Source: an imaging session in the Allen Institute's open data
# A drifting eye hands a familiar picture from cell to cell in mouse visual cortex

This mouse did not hold its eye still. For over an hour the eye crept slowly in one direction and snapped back, typically after about twenty seconds. The movement covered only a few degrees, but it was enough to change which excitatory neurons answered a picture the animal had known for many sessions. While the same photograph flashed again and again, one cell fell silent, another took over, and a jump of the eye brought the first one back.

Two other things mark the session. The mouse abandoned its task after 24 minutes, and its visual cortex showed no detectable step. And a small group of deep cells tended to burst when the animal roused itself, with or without a picture on the screen.

## The circuit and the experiment

Primary visual cortex (V1) is the main cortical target of the visual thalamus. Its neurons each respond to a small patch of the retina, their receptive field. The neighbouring lateromedial area (LM) receives much of its input from V1 and projects back to it.

In this Allen Institute session, 815 excitatory cells of a six-month-old male mouse were imaged about 11 times a second with the calcium indicator GCaMP6f. V1 contributed 466 cells at nominal depths of 75, 275 and 340 µm. LM contributed 349 at 75, 175, 275 and 345 µm. Responses are given as percentage changes in fluorescence (ΔF/F), or as relative activity inferred from the calcium transients.

The head-fixed mouse watched one of eight photographs flash for a quarter of a second every three quarters of a second, and earned water by licking when the picture changed. It had seen these pictures in 28 earlier sessions. Occasionally a flash was left out. Five minutes of grey screen came before and after the hour-long task, and a short film, repeated ten times, ended the session. The mouse often fidgeted on its wheel but hardly ran, exceeding 5 cm/s less than 1% of the time.

More than half of the cells showed some preference among the pictures, but only a minority responded strongly. In all, 186 (23%) distinguished among the pictures and gave at least 5% ΔF/F to their favourite. I call these picture cells. They reached half their response about 90 ms after flash onset, and 136 of them responded less than half as much to their second-best picture. In V1 their share rose with depth, from 16% to 23% to 49%. Many other cells were visual too: 288 of the remaining 629 responded reproducibly to the film.

## 1. Cells take turns as the eye drifts

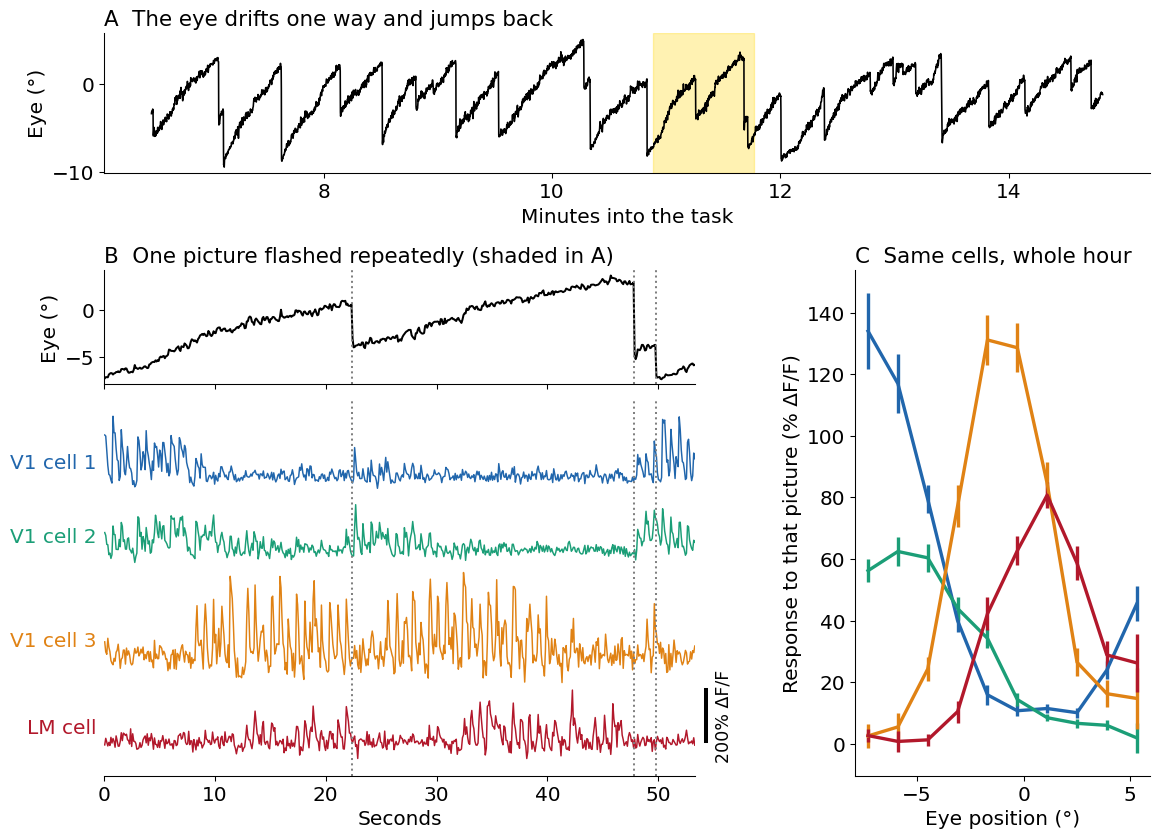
The eye traced a horizontal sawtooth (panel A). During the task it made 152 rapid jumps, or saccades, and 139 went the same way. These had a median size of about 5° and came a median of 21 seconds apart. Between them the eye drifted back at about 0.2° per second, in the same direction in 115 of 116 intervals. In the last 20 minutes the drift slowed to 0.07° per second and the jumps came 44 seconds apart. The eye spent 90% of the time within a range of about 12°. The sawtooth was already present on the opening grey screen, so the flashes did not cause it. All angles here rest on an assumed eye geometry and are approximate.

Panel B shows four especially clear cells during 53 seconds of a single picture. Two V1 cells respond at first and then fade. A third takes over, and an LM cell joins late. Watched alone, the first two would seem to be adapting and the others to be growing more sensitive. But the saccades rewind the sequence, and across the whole hour each cell keeps its own preferred eye position (panel C). The third cell gives about 130% ΔF/F at its best position and 25% or less some 4° to either side.

Eye position predicted responses on held-out trials in 103 of the 186 picture cells (55%), where chance would give about two. In those cells, the response at the worst eye position was typically 17% of that at the best. Averaged over all picture cells, eye position explained a modest 6% of the flash-to-flash variance. It explained more than 10% in 45 cells, and 58% in the most extreme.

Brief movements and pupil dilations together explained about as much as eye position did, but a separate part of the variance. Pupil size, brain motion and elapsed time each explained under 2% on average. The effect of gaze survived allowing for all of them. Nor was it background glow: in the surrounding tangle of axons and dendrites, gaze explained under 1% on average.

The probable mechanism is plain optics. Receptive fields are fixed to the retina, so a drifting eye drags them across the photograph, and an edge that suits one cell moves on to suit another. A recent preprint reports that small eye movements account for much of the response variability in the foveal V1 of marmosets (PMC13738441). This session shows that they can matter in a mouse too, despite its much coarser vision.

## 2. A saccade swaps some of the active cells within one flash

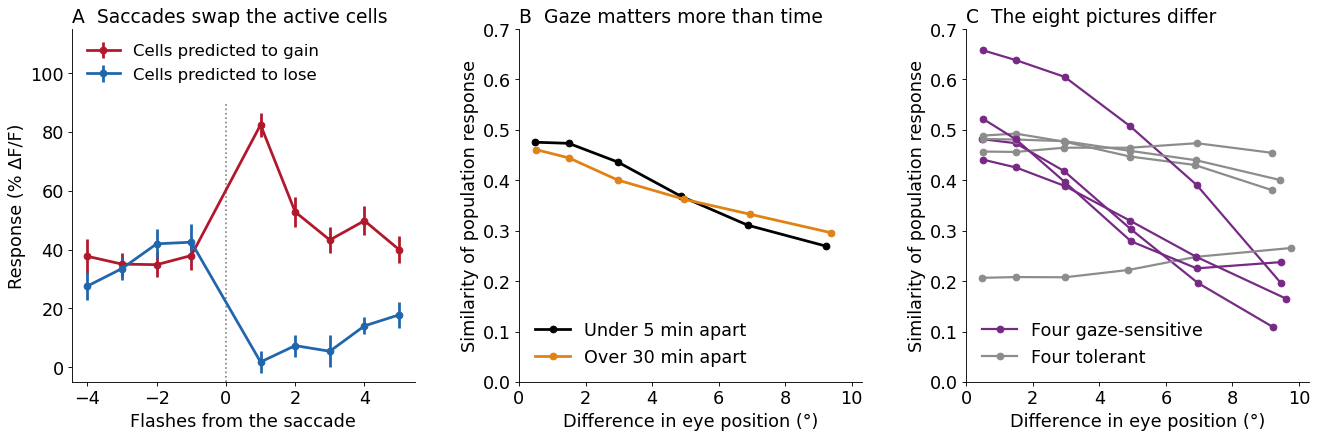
Saccades provide a natural experiment, because they move the eye abruptly while the picture stays the same. For 71 saccades in the middle of a run of repeats, each cell's gaze preference, measured at other times, predicted whether it should gain or lose. The population shifted in the predicted direction after 64 of them. Cells expected to lose fell from 43% to 2% ΔF/F on the very next flash (panel A). The fading signal of earlier flashes exaggerates that fall, and their inferred activity dropped by about 70%. Cells expected to gain rose from 38% to 82%, then settled at 40 to 50%.

The cortex might instead have been receiving a signal about the position of the eye itself. Such a signal should act alike for every picture, and this effect did not. Predicted and observed changes correlated at 0.37 when the prediction came from the same picture, and at 0.01 when it came from another. Likewise, eye position could be read from a single flash for seven of the eight pictures, with correlations of 0.56 to 0.76. A readout trained on one picture largely failed on the others, at 0.04 to 0.16. What the cells report is mostly the image on the retina.

This poses a problem for the animal. Modelling of this task suggests that mice detect a change because a new picture drives synapses that repetition has not yet depressed (PMC8480767). A saccade also recruits fresh cells. While the mouse was working, the first flash after a saccade evoked 2.3 times the activity of an average repeat, close to the 2.4 times evoked by a true change. Most of this surge was not due to the shifted image, however. The flash before the saccade already evoked about 1.8 times the average, probably because saccades usually came during bouts of body movement.

The mouse was not obviously fooled. It licked after 6 of 27 flashes that followed a saccade (22%), compared with 17% of other repeats and 66% of true changes. The sample is small, but the sheer amount of activity in these cells seems insufficient to trigger a lick. My guess is that downstream circuits either discount activity around saccades or attend to which cells are firing.

## 3. At a given gaze the code is stable for the hour

With the eye in the same place to within 1°, population responses to the same picture, averaged over four flashes, correlated at 0.48 when less than five minutes apart. They still correlated at 0.46 when more than half an hour apart. A gaze difference of 5° cut the correlation to about 0.36, and one of 8 to 12° cut it to 0.26 (panel B above). Different pictures gave correlations near zero. One typical saccade could therefore alter the pattern of activity more than half an hour of elapsed time.

The pictures were not equally vulnerable (panel C). For four of them, similarity fell from 0.52 to 0.19 over the largest gaze difference. For the other four it barely moved, from 0.41 to 0.37, although one of these evoked only a weak pattern at any gaze. The tolerant pictures may have offered broad or horizontal features to these receptive fields, which a sideways shift would leave unchanged. The pictures were not available to check this.

Enough cells held steady to preserve identity. A single flash revealed which of the eight pictures was on the screen 93% of the time. A readout trained at one extreme of gaze scored 91 to 92% there, and still 80 to 83% at the other extreme. Tolerance to position is thus available from the population even though many of its members lack it.

## 4. The mouse quits abruptly, and the change response fades slowly

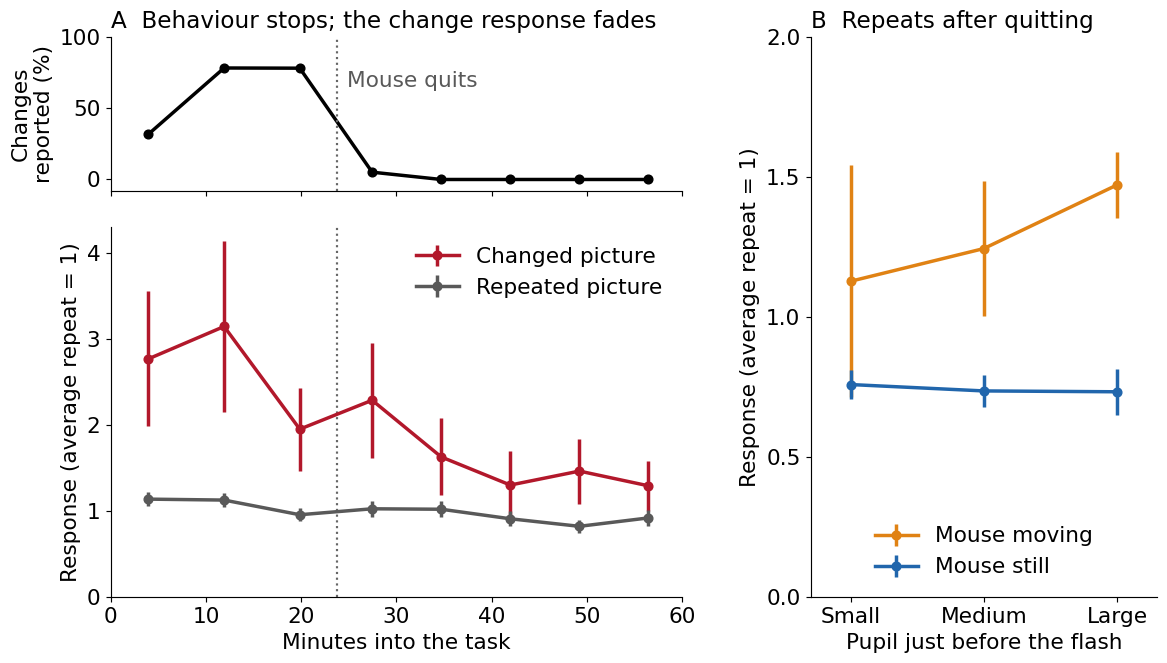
The mouse reported 50 of 77 changes in the first 24 minutes, with many premature licks. It reported 2 of the remaining 202.

Picture cells showed no step at that moment, although a drop of up to about a quarter could have been missed (panel A). In the eight minutes before it, the mouse caught 25 of 32 changes, and a change evoked 1.9 times the activity of an average repeat at the same gaze. In the seven minutes after, the mouse caught 2 of 39, and the figure was 2.3. During the working period, detected and missed changes also evoked similar activity, about 2.3 times a repeat. A readout trained while the mouse worked identified 97% of the changed pictures after it had quit.

A slow decline ran through the hour instead. The change response fell from about 3 in the first 16 minutes to 1.3 in the last 22, while the response to repeats fell from 1.1 to 0.9. Movement accounts for the loss in repeats. Small wheel movements accompanied 90% of flashes while the mouse worked and 14% in the last 22 minutes. When the mouse was still, repeats evoked 0.7 to 0.8 both early and late.

Even in the idle mouse, repeats evoked nearly twice as much activity around a movement as during stillness. A wide pupil also went with larger responses, but only because it often accompanied movement. In the still mouse, repeats evoked the same activity at every pupil size (panel B). The boost probably comes from the arousal or motor signals that accompany a fidget.

A common gain cannot explain why changes lost more than repeats. The task itself offers a partial reason. Premature licks postpone the next change, so the working mouse saw a median of 19 flashes per picture and the idle mouse only 12. Changes after long runs evoked more activity, as expected if the other pictures' inputs have had longer to recover. Indeed, a picture that returned within 30 seconds evoked 1.3 times a repeat, and one absent for over two minutes evoked 2.4. A gradual loss of attention may have contributed too. My guess is that the decision to stop was made elsewhere in the brain, perhaps because thirst had eased.

## 5. Deep cells burst when the mouse rouses

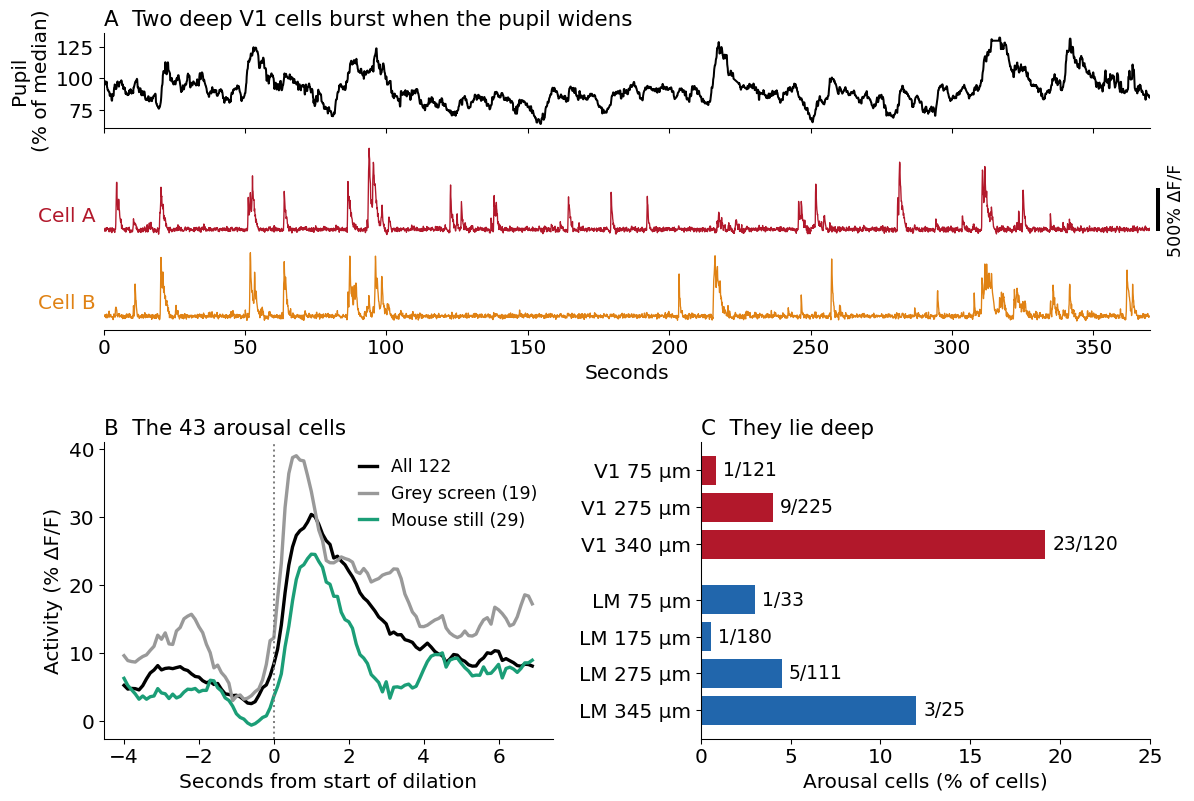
The pupil widened abruptly 122 times, by a median of 20%. Forty-three cells reliably rose by more than 3% ΔF/F at these moments, where chance would give fewer than one. Counting weaker increases, about a fifth of all cells took part. No cell was suppressed to a comparable degree, although suppression is hard to see in such quiet cells. Activity peaked about one second after dilation began, a second or more before the pupil was widest.

The 43 arousal cells lay deep. They made up 3 of 334 cells at 75 to 175 µm, 14 of 336 at 275 µm, and 26 of 145 in the deepest planes. Deep cells were more active in general, which makes any response easier to detect. The gradient was weaker, but still present, among the most active cells alone.

The bursts needed neither pictures nor locomotion. Cells chosen on other dilations also responded during 16 of 19 dilations on the grey screen. They responded during 27 of 29 with no wheel movement, lick or saccade, although facial movements were not measured. About half of the arousal cells, 21 of 43, were also picture cells, so the two signals share neurons.

The two most unusual cells of the session belonged to this group (panel A). They sat about 160 µm apart in the deepest V1 plane. Their average bursts at a dilation peaked at 230% and 160% ΔF/F, yet their signal fell during most pictures. On the grey screen these two cells alone produced a fifth of the inferred activity of all 815. That share reflects the size of their calcium signals and should not be read as a spike count.

Other work shows that rapid dilations follow bursts in the noradrenaline axons of the cortex, and longer ones accompany activity in acetylcholine axons (PMC5105162). Those inputs, or an arousal signal relayed by the thalamus, are plausible drivers. The deep cell bodies were larger than the superficial ones, about 15 µm across against 12 µm, and may include cells of upper layer 5. Their layer was not verified.

## 6. Cells that respond to a missing flash prefer a blank screen

When a flash was omitted, most of the population stayed quiet, but 22 cells (3%) ramped up. Their signal climbed until the next picture arrived and then dropped.

This resembles a signal of violated expectation, but two observations favour something simpler. The same climb began in the ordinary gaps between flashes, and an omission merely let it continue. And 20 of the 22 cells were more active during the long grey periods than during the task, by a median factor of 2.8, when no flash was due at all. Picture cells did the opposite, typically dropping to a fifth of their task activity.

These cells are probably held down by inhibition that each picture recruits, and escape when the screen stays blank. Eight of them were also arousal cells, but both groups came mainly from the most active cells, which explains much of that overlap.

## 7. A tight ensemble exists only while its picture is shown

One picture drove about twice as much activity in deep V1 as any other. Fourteen cells responded strongly to it at the same end of the gaze range. Thirteen were in V1, spread over all three depths and nearly 300 µm sideways, and one was in LM. Their responses rose and fell together from flash to flash, with a mean correlation of 0.70. Allowing for gaze, pupil, movement and time still left 0.58.

A strongly interconnected group might be expected to fire together in other settings too. This one did not. With shared background fluorescence removed, its mean correlation was 0.00 on the grey screen, where most members were nearly silent. It was also 0.00 during the film, although seven members responded reproducibly to the film. Cells that look interchangeable under one photograph evidently have different preferences when offered more to see.

The wider population agreed. On the grey screen, cells that preferred the same picture were no more correlated than cells that preferred different ones, before or after the task. There was no sign that these very familiar pictures were being replayed, although calcium imaging would miss sparse single spikes.

Distance mattered a little. Spontaneous correlations in inferred activity fell from 0.014 for cells 20 to 50 µm apart to 0.006 beyond 200 µm, and were 0.004 between V1 and LM. Near neighbours shared a favourite picture about as often as distant cells did, 18% against 16%.

The ensemble is most simply explained by common input from one feature of one picture, whose strength varies from flash to flash. Recurrent connections may amplify that input, but they did not detectably ignite the group by themselves.

## What this one session shows

In this mouse, visual cortex kept a stable map from retinal image to active cells for an hour. Eye position helped choose which cells responded, bouts of movement enlarged their responses, and arousal drove bursts in a deep minority. The animal's decision to stop working left no detectable step. The mechanisms proposed here are inferences, since nothing was manipulated. Why this eye drifted so persistently in one direction is unknown, and other mice may hold their gaze better. Where an eye does drift like this one, a cell that seems to tire of a familiar picture may simply be looking at a different part of it.

